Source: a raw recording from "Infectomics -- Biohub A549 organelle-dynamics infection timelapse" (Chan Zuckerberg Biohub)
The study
Live A549 human lung adenocarcinoma cells carrying a fluorescent organelle reporter and a viral-infection sensor are filmed on Mantis, a correlative label-free and light-sheet microscope. With this marker the archive has uninfected (well A2) and Zika virus, MOI 5 (well B2) fields, nine of each.

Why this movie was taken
It is one uninfected control field (no virus or vehicle added) of a systematic collection comparing organelles with and without infection; it was not chosen for any event. Top: fluorescence, green = TOMM20 (mitochondria), magenta = mCherry infection sensor. From general knowledge, not the record, such sensors are anchored in the endoplasmic reticulum and move to the nucleus once cut by viral protease. Bottom: label-free phase, same field, one plane. 0.186 µm per pixel; 55 frames, 30 min apart, 3 to 30 h after the plate's other wells were infected (taking the archive's time as the first frame). Fluorescence is a projection that may not span the cells' depth, with gamma 0.7 and fixed contrast; bright parts can saturate. Bleaching, drift and focus are uncorrected. Fields of one well may overlap.

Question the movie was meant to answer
Without virus, how do the mitochondria, the sensor signal and the cells look over this period, and does anything change?

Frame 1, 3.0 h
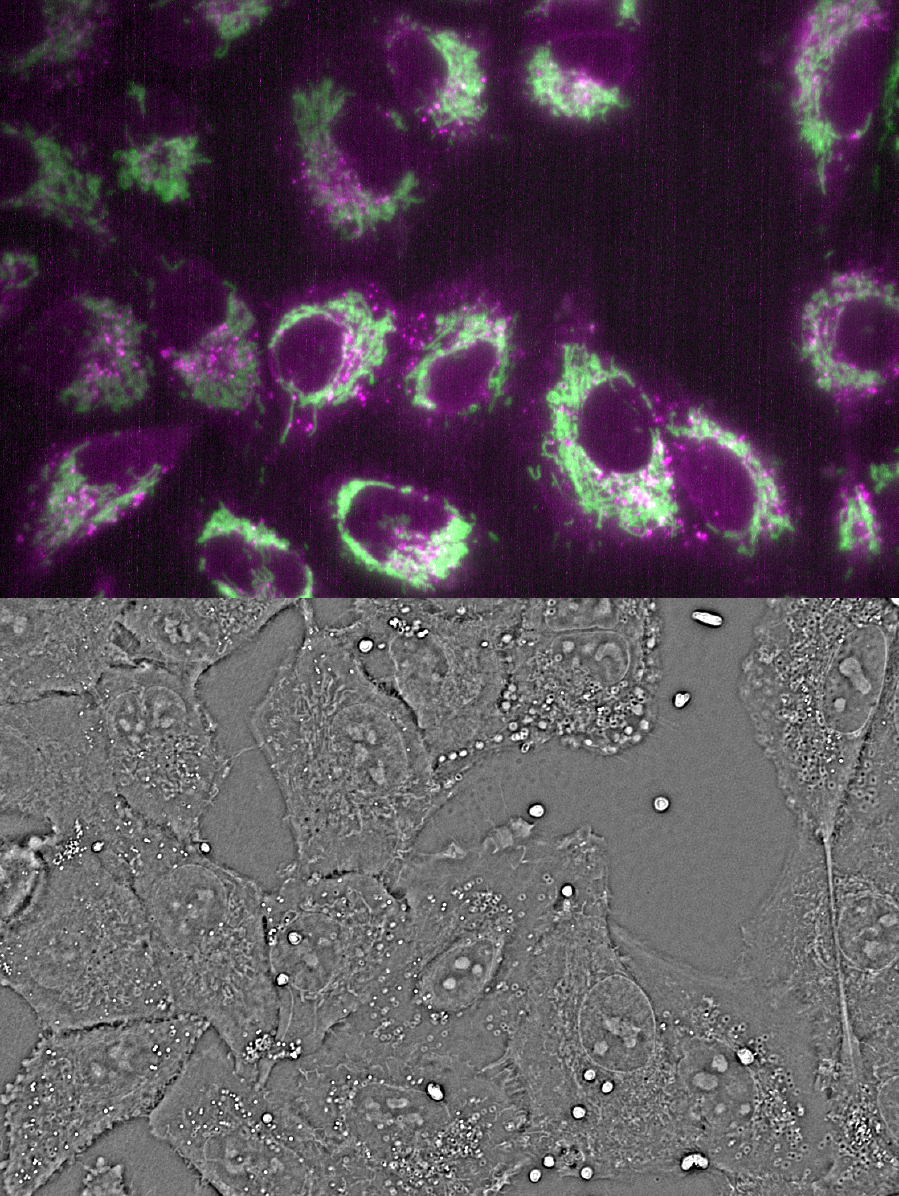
These are A549 cells, a lung adenocarcinoma line of alveolar epithelial origin, growing as a spread, incomplete sheet with open substrate still available. TOMM20 is a receptor of the outer-membrane import complex, so it outlines mitochondria, which normally move along microtubules and balance fusion against fission. The infection sensor is probably ER-anchored and would send mCherry to the nucleus when cut by viral protease. With no virus here, the field tests how much mitochondria, sensor and cells change through ordinary growth, migration, division and time in culture.

At 3 h the cells look healthy: they are flat, with smooth oval nuclei, prominent nucleoli and broad thin margins. Their mitochondria form dense tubular networks, wrapped around the nucleus or gathered on one side, with a few separate tubules reaching outward and no widespread fragmentation. TOMM20 brightness differs between cells, perhaps through reporter expression or depth.

The sensor gives a weak diffuse haze, including over nuclei, plus bright puncta among and beyond the mitochondria. The puncta are possibly lysosomes, where mCherry resists degradation, though this frame cannot identify them. Because a projection can overlay cytoplasm on the nucleus, this faint nuclear signal is best taken as the uninfected baseline, not as cleavage. Phase-dense granules and vesicles, perhaps lipid droplets or endolysosomes, crowd some cells more than others.

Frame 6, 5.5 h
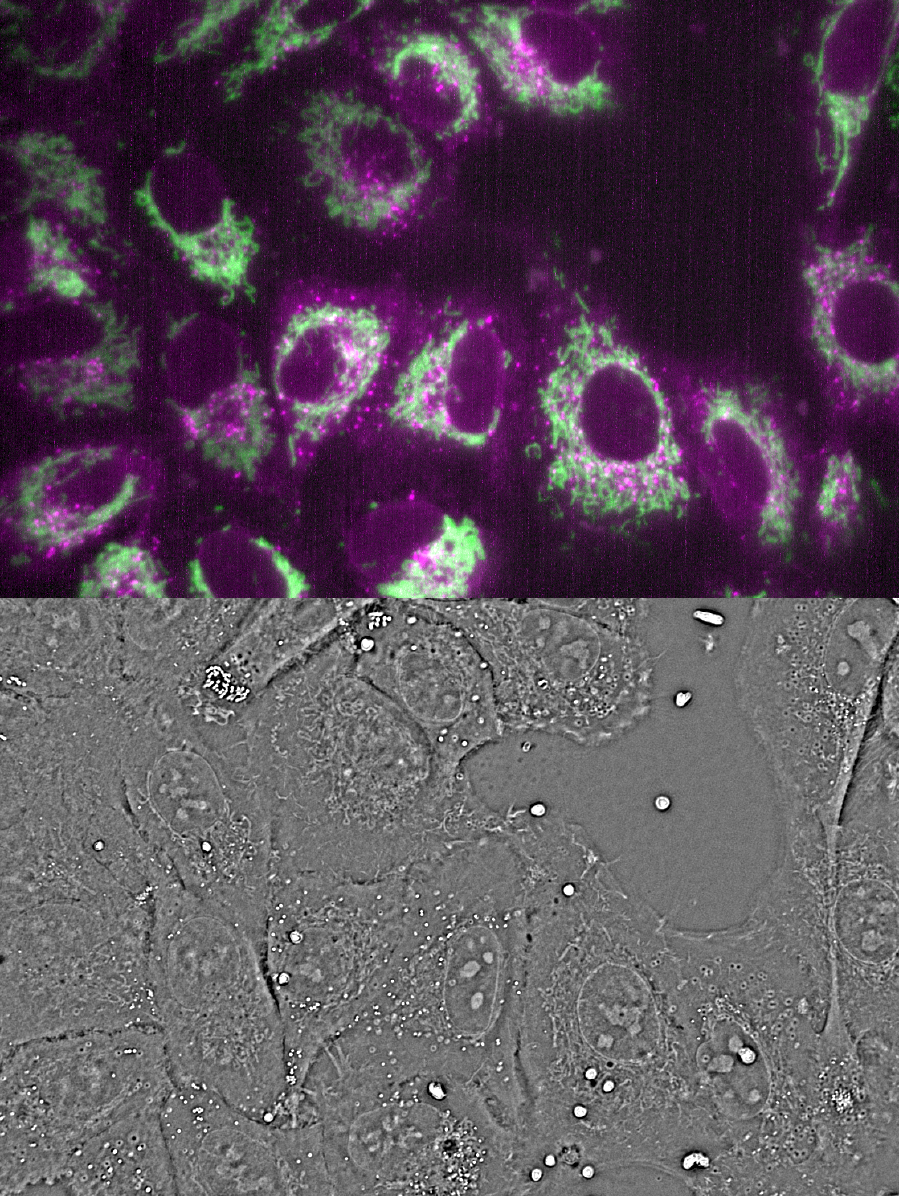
The cells are spreading and migrating to close the sheet. The cleft between the left-hand cells and the upper central cell narrows over the first two hours and is sealed by 5.5 h, while thin lamellae, probably driven by actin polymerisation, encroach on the larger gap. No division is visible, so spreading and movement account for the added coverage.

The mitochondria reposition with their cells while staying tubular. In the upper-left cell they stretch into a tail toward its lower neighbour until 5.0 h, then draw back into a compact mass beside the nucleus. The lower central cell's perinuclear ring shifts into a cap on one side, whereas the upper central cell's crescent becomes nearly a ring. Microtubule transport, nuclear movement and changing cell shape could all contribute; none can be separated here.

The sensor remains hazy and punctate, with no cell developing a distinctly bright nucleus, which supports the uninfected baseline.

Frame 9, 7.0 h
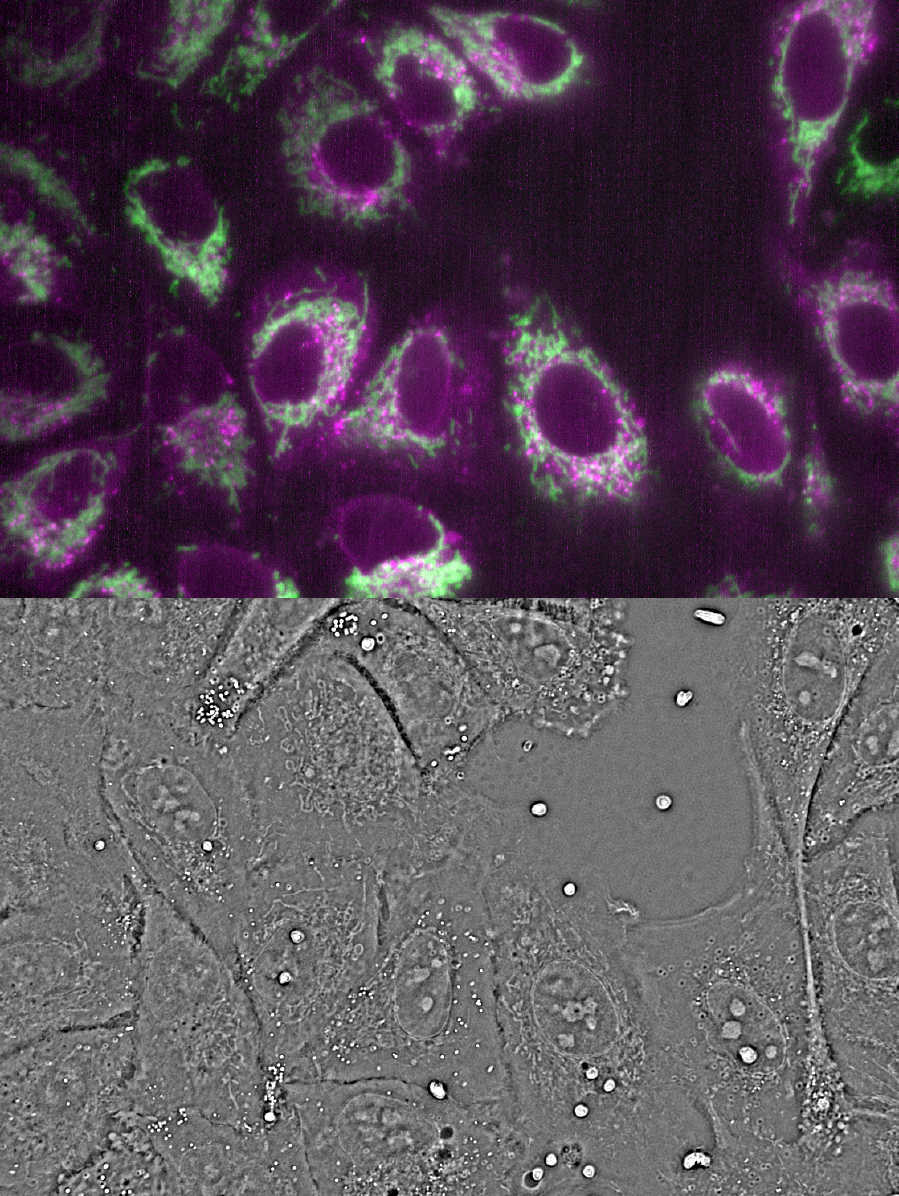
The cells change shape more than they travel, and net closure of the gap is slow. Most cells shift together by about 5 µm toward the left between 5.5 and 7.0 h, but other fields on the plate shift the same way at the same time, so this is mostly stage drift; the bright debris, which stays put, sits at the same place in other fields and therefore lies in the optics, not on the substrate. With that shared shift removed, the large ring cell and its left neighbour crawl only about 3 to 4 µm in 1.5 h. The gap's right margin and the upper cell's edge both move about as far as the whole field, so neither shows a clear advance or retreat.

Mitochondria follow the shape changes without fragmenting. The rightmost crescent in the lower row closes into a ring as its cell becomes more compact; in the left-central cell, a tail of tubules lengthens by 6.5 h and shortens again by 7.0 h, probably as its rear end extends and retracts.

A cell with strong TOMM20 but little sensor comes further into view at the right edge, showing that the two reporters vary independently. The compact cell's nuclear haze looks slightly stronger, probably from greater thickness; no nucleus stands out clearly from its cytoplasm. No division is visible.

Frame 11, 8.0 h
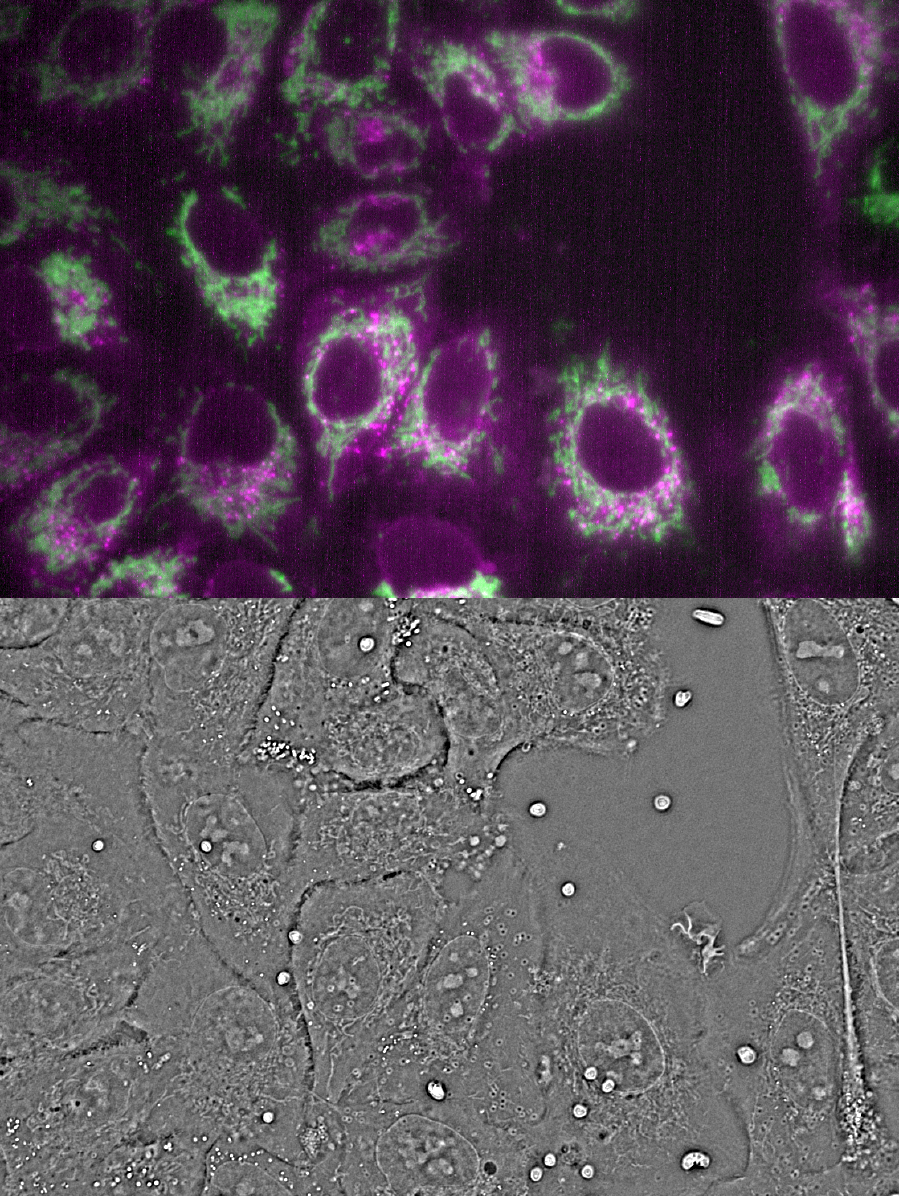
The upper central cell divides, the first mitosis seen here and proof that the culture is proliferating. Still spread at 7.0 h, it is a sphere by 7.5 h, held by retraction fibres that probably preserve its adhesive footprint for respreading. A central bar excludes sensor and mitochondria, consistent with chromosomes on a metaphase plate. By 8.0 h two daughters lie either side of the plate's former position, already flattening.

Both daughters inherit TOMM20-labelled mitochondria. Their brightest sensor puncta cluster mainly on the sides facing away from each other, perhaps endolysosomes gathered near the former spindle poles. Neither nucleus fills with mCherry, so division has not mimicked infection.

Neighbours keep tubular networks, and the compact right-hand cell lengthens again, so its compaction was reversible. Nearly all cells now shift together by about 8 µm, toward the right and downward. Other fields on the plate jump the same way, so this is stage drift and says nothing about migration.

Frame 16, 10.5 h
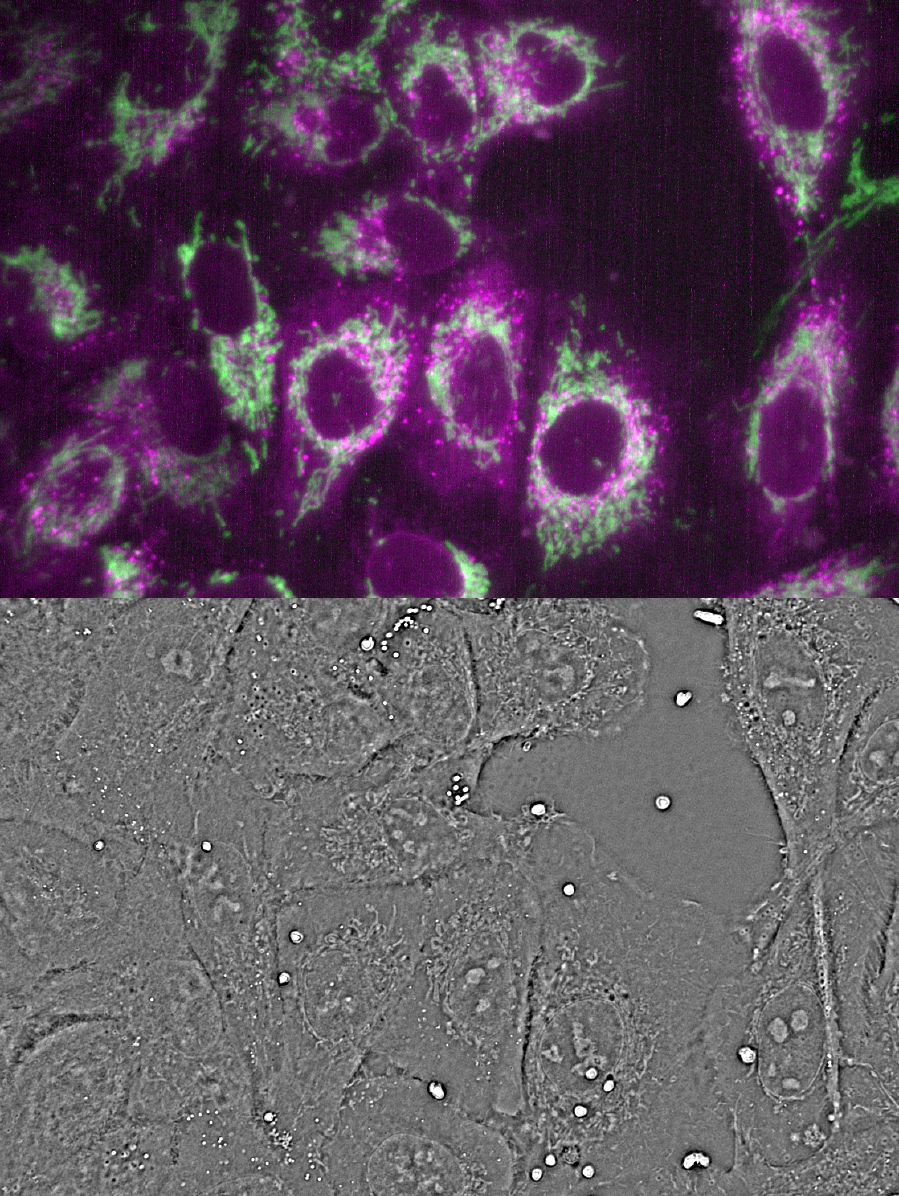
The two daughters rebuild an interphase layout and rejoin the sheet. They spread flat, the sharp border around them fades, and their nuclei move from roughly 14 to 23 µm apart. In the lower daughter, mitochondria first ring the nucleus, then by 10.0 to 10.5 h gather with the sensor puncta on one side. The upper daughter has a similar cluster, perhaps organised around each centrosome and its microtubules.

Elsewhere, cells still crawl. The ring cell and the neighbour to its left converge by about 10 µm, moving in opposite directions, which uniform drift cannot produce. The upper right cell advances several micrometres along the gap's margin, narrowing it. A long thin strand, present since 3 h, runs down from this cell across its lower neighbours and is probably its trailing tail. The granules, mitochondria and sensor puncta at the strand's far end now spread up along it toward the cell body, probably as the rear is recovered. The cell at the right edge, with strong TOMM20 and little sensor, sends a separate thin process slanting across this strand toward the gap by 10.5 h, with mitochondria strung along it, probably carried on microtubules.

Networks remain tubular, and no nucleus fills with mCherry. Puncta look more scattered in several cells, though focus may contribute. No further division is visible.

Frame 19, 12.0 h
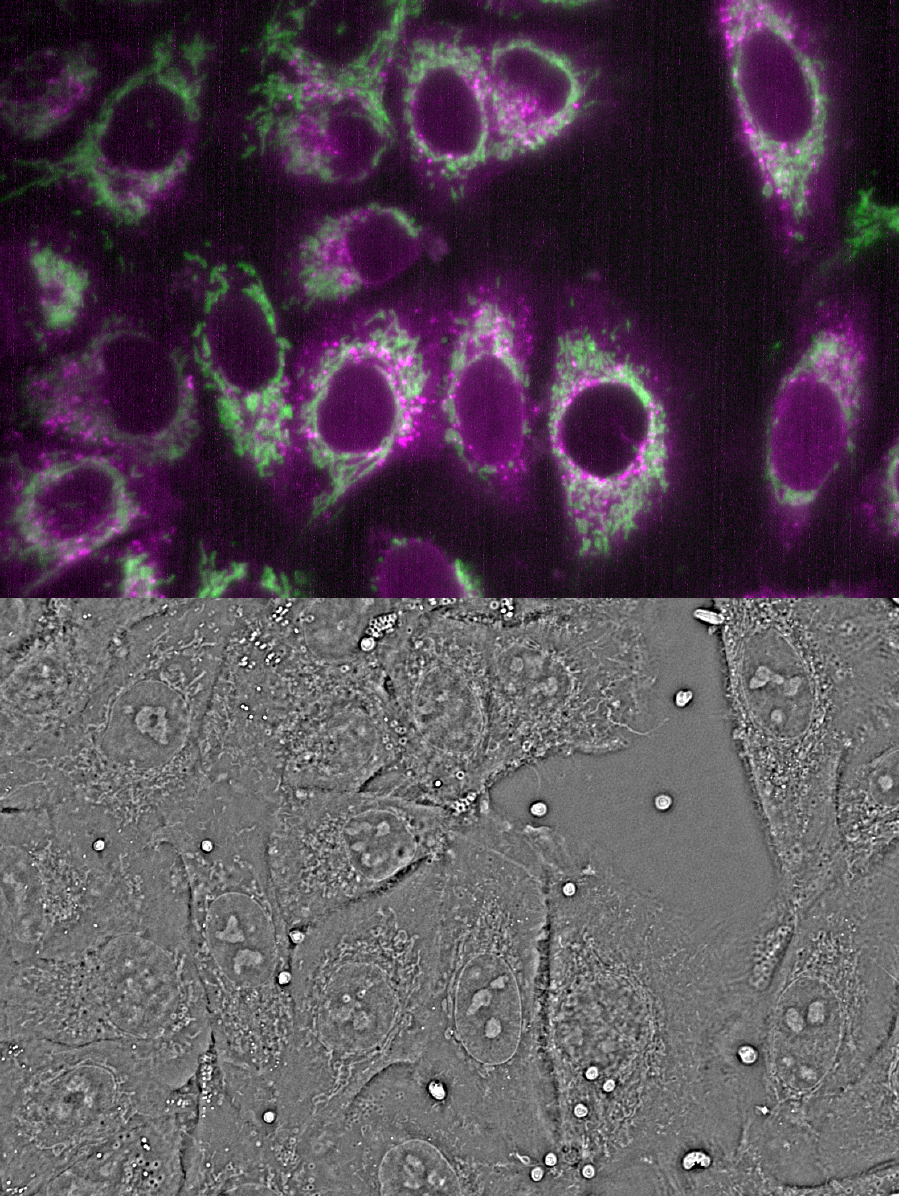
Two long processes disappear at the right side within half an hour. The upper right cell's probable tail still crosses its lower neighbour at 10.5 h but is gone by 11.0 h, and granules and mitochondria crowd into the cell's lower tip, so the tail was probably pulled in. Over the same interval the edge cell with strong TOMM20 empties its slanting process, and its mitochondria gather into a compact clump at the field's edge. Crumpled, vesicle-rich material remains beside the gap at 12.0 h, perhaps residue or the tip of the withdrawn process. Such speed suggests lost adhesion followed by actomyosin contraction, with mitochondria carried along.

What appears to be the lower daughter also draws in: its nucleus moves about 9 µm away from the gap, its lower border turns oblique, and a small sensor-positive bleb forms by 11.5 h. The upper cell's front frays into fine fibres, probably retraction fibres, so the gap barely closes.

Many nuclei lose overlying mitochondria together while peripheral puncta fade, which points to a focus shift rather than coordinated remodelling. Networks stay largely tubular. The ring cell's nucleus loses about half its haze between 11.5 and 12.0 h while its neighbour's hardly changes, opposite to a cleavage response. No division is visible.

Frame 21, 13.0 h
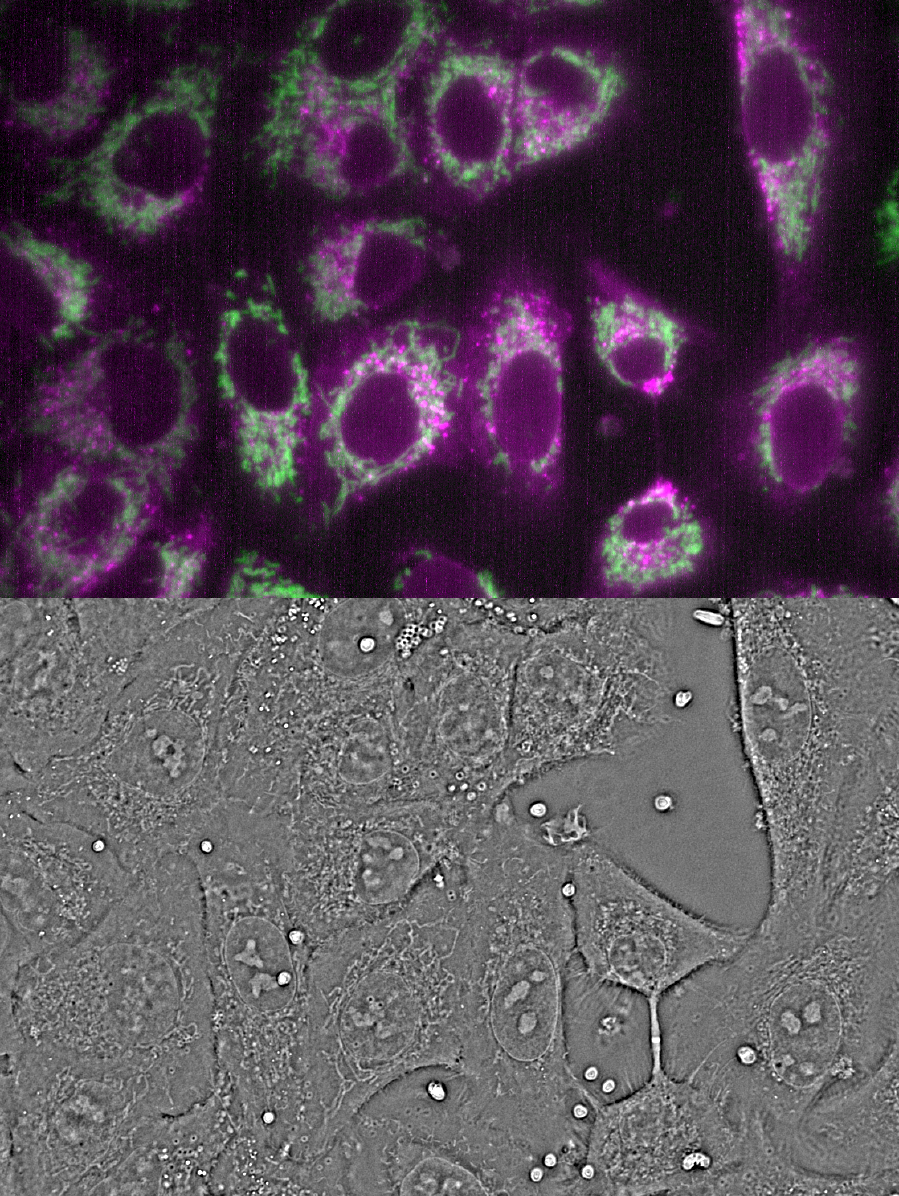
The ring cell divides, the second mitosis seen here, and its daughters are nearly separate. At 12.0 h it was still spread, but its large nucleus was mottled without clear nucleoli, so it was probably in prophase; I would now link the nuclear darkening to mitotic entry. By 12.5 h it has rounded up and is pinched at its middle, probably by an actomyosin ring. By 13.0 h two flattening daughters are tied by a taut bridge about 16 µm long, with a bright central knob that is probably the midbody. Crawling apart would stretch it before abscission.

The mitochondria are shorter pieces spread through both halves at 12.5 h, as expected from the fission that accompanies mitosis, then collect around the daughter nuclei. Sensor puncta crowd the furrow and end up facing the bridge, opposite to the first division, so my pole-clustering idea is not general. The small daughter nuclei do not fill with mCherry. The upper daughter now borders the gap; neighbouring networks remain tubular.

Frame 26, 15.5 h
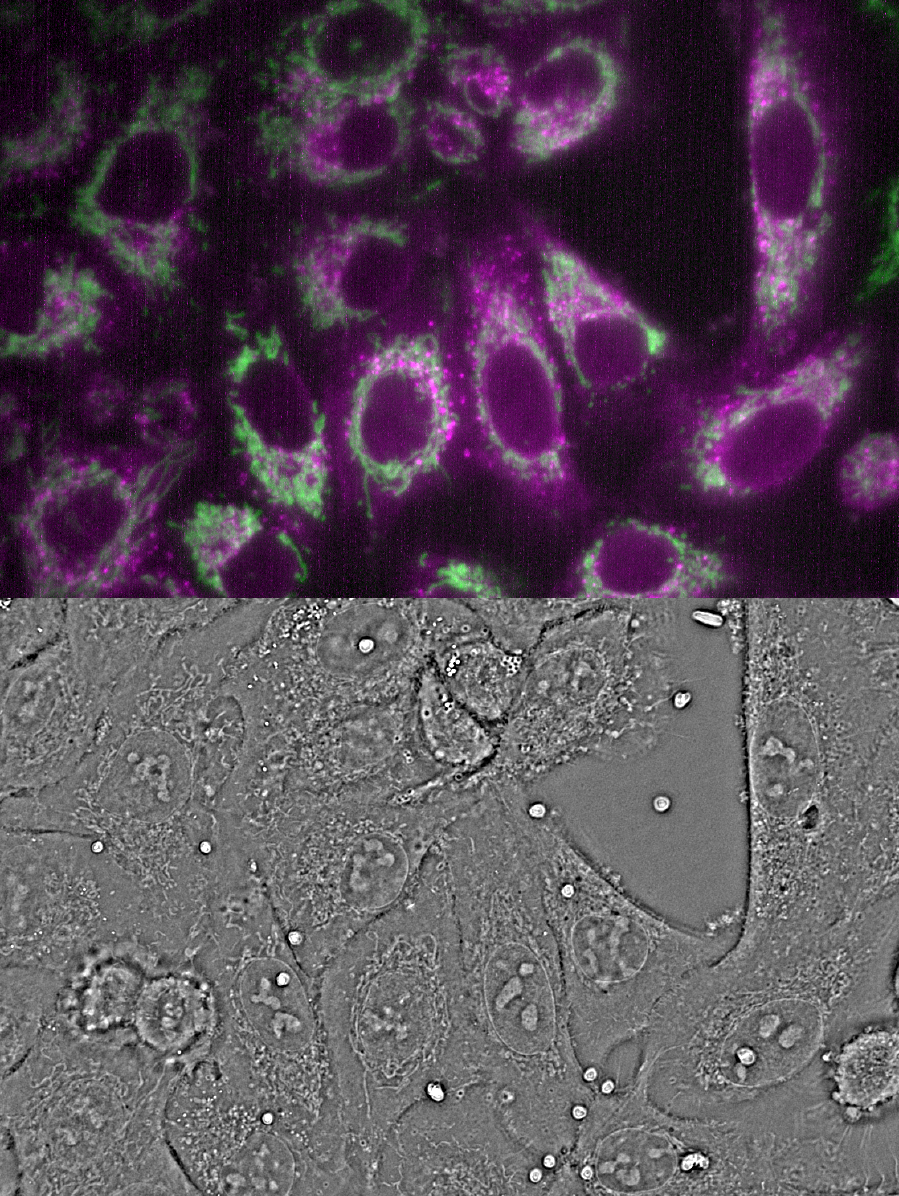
Two more cells divide, the third and fourth clear mitoses seen here, so the uninfected culture keeps proliferating. The upper cell beside the gap is spread at 14.5 h, a sphere at 15.0 h and two adjoining daughters by 15.5 h. The large lower-left cell goes from spread to two round daughters within the last half hour. Its large nucleus was already grainy at 13.0 h, so that look alone may mark G2 rather than prophase. Their dim mitochondria may partly lie outside the projected depth. Two cells at the field's margin are probably mitotic too: one at the lower edge thickens and blebs strongly at 13.5 h with its mitochondria in short scattered pieces, then is flat around one small nucleus by 14.0 h, as if a sister lay out of view; another at the right edge is round by 15.5 h.

The ring cell's daughters re-enter interphase: their nuclei enlarge, nucleoli return, and puncta leave the bridge side by 14.0 h. The bridge persists as a straight strand, shortens by 14.5 h and is gone by 15.0 h as lamellae fill the space beneath; abscission is likely but not resolved. The upper daughter's mitochondria stretch along the gap's edge. Its nucleus gains haze only to its neighbours' level, arguing against sensor cleavage.

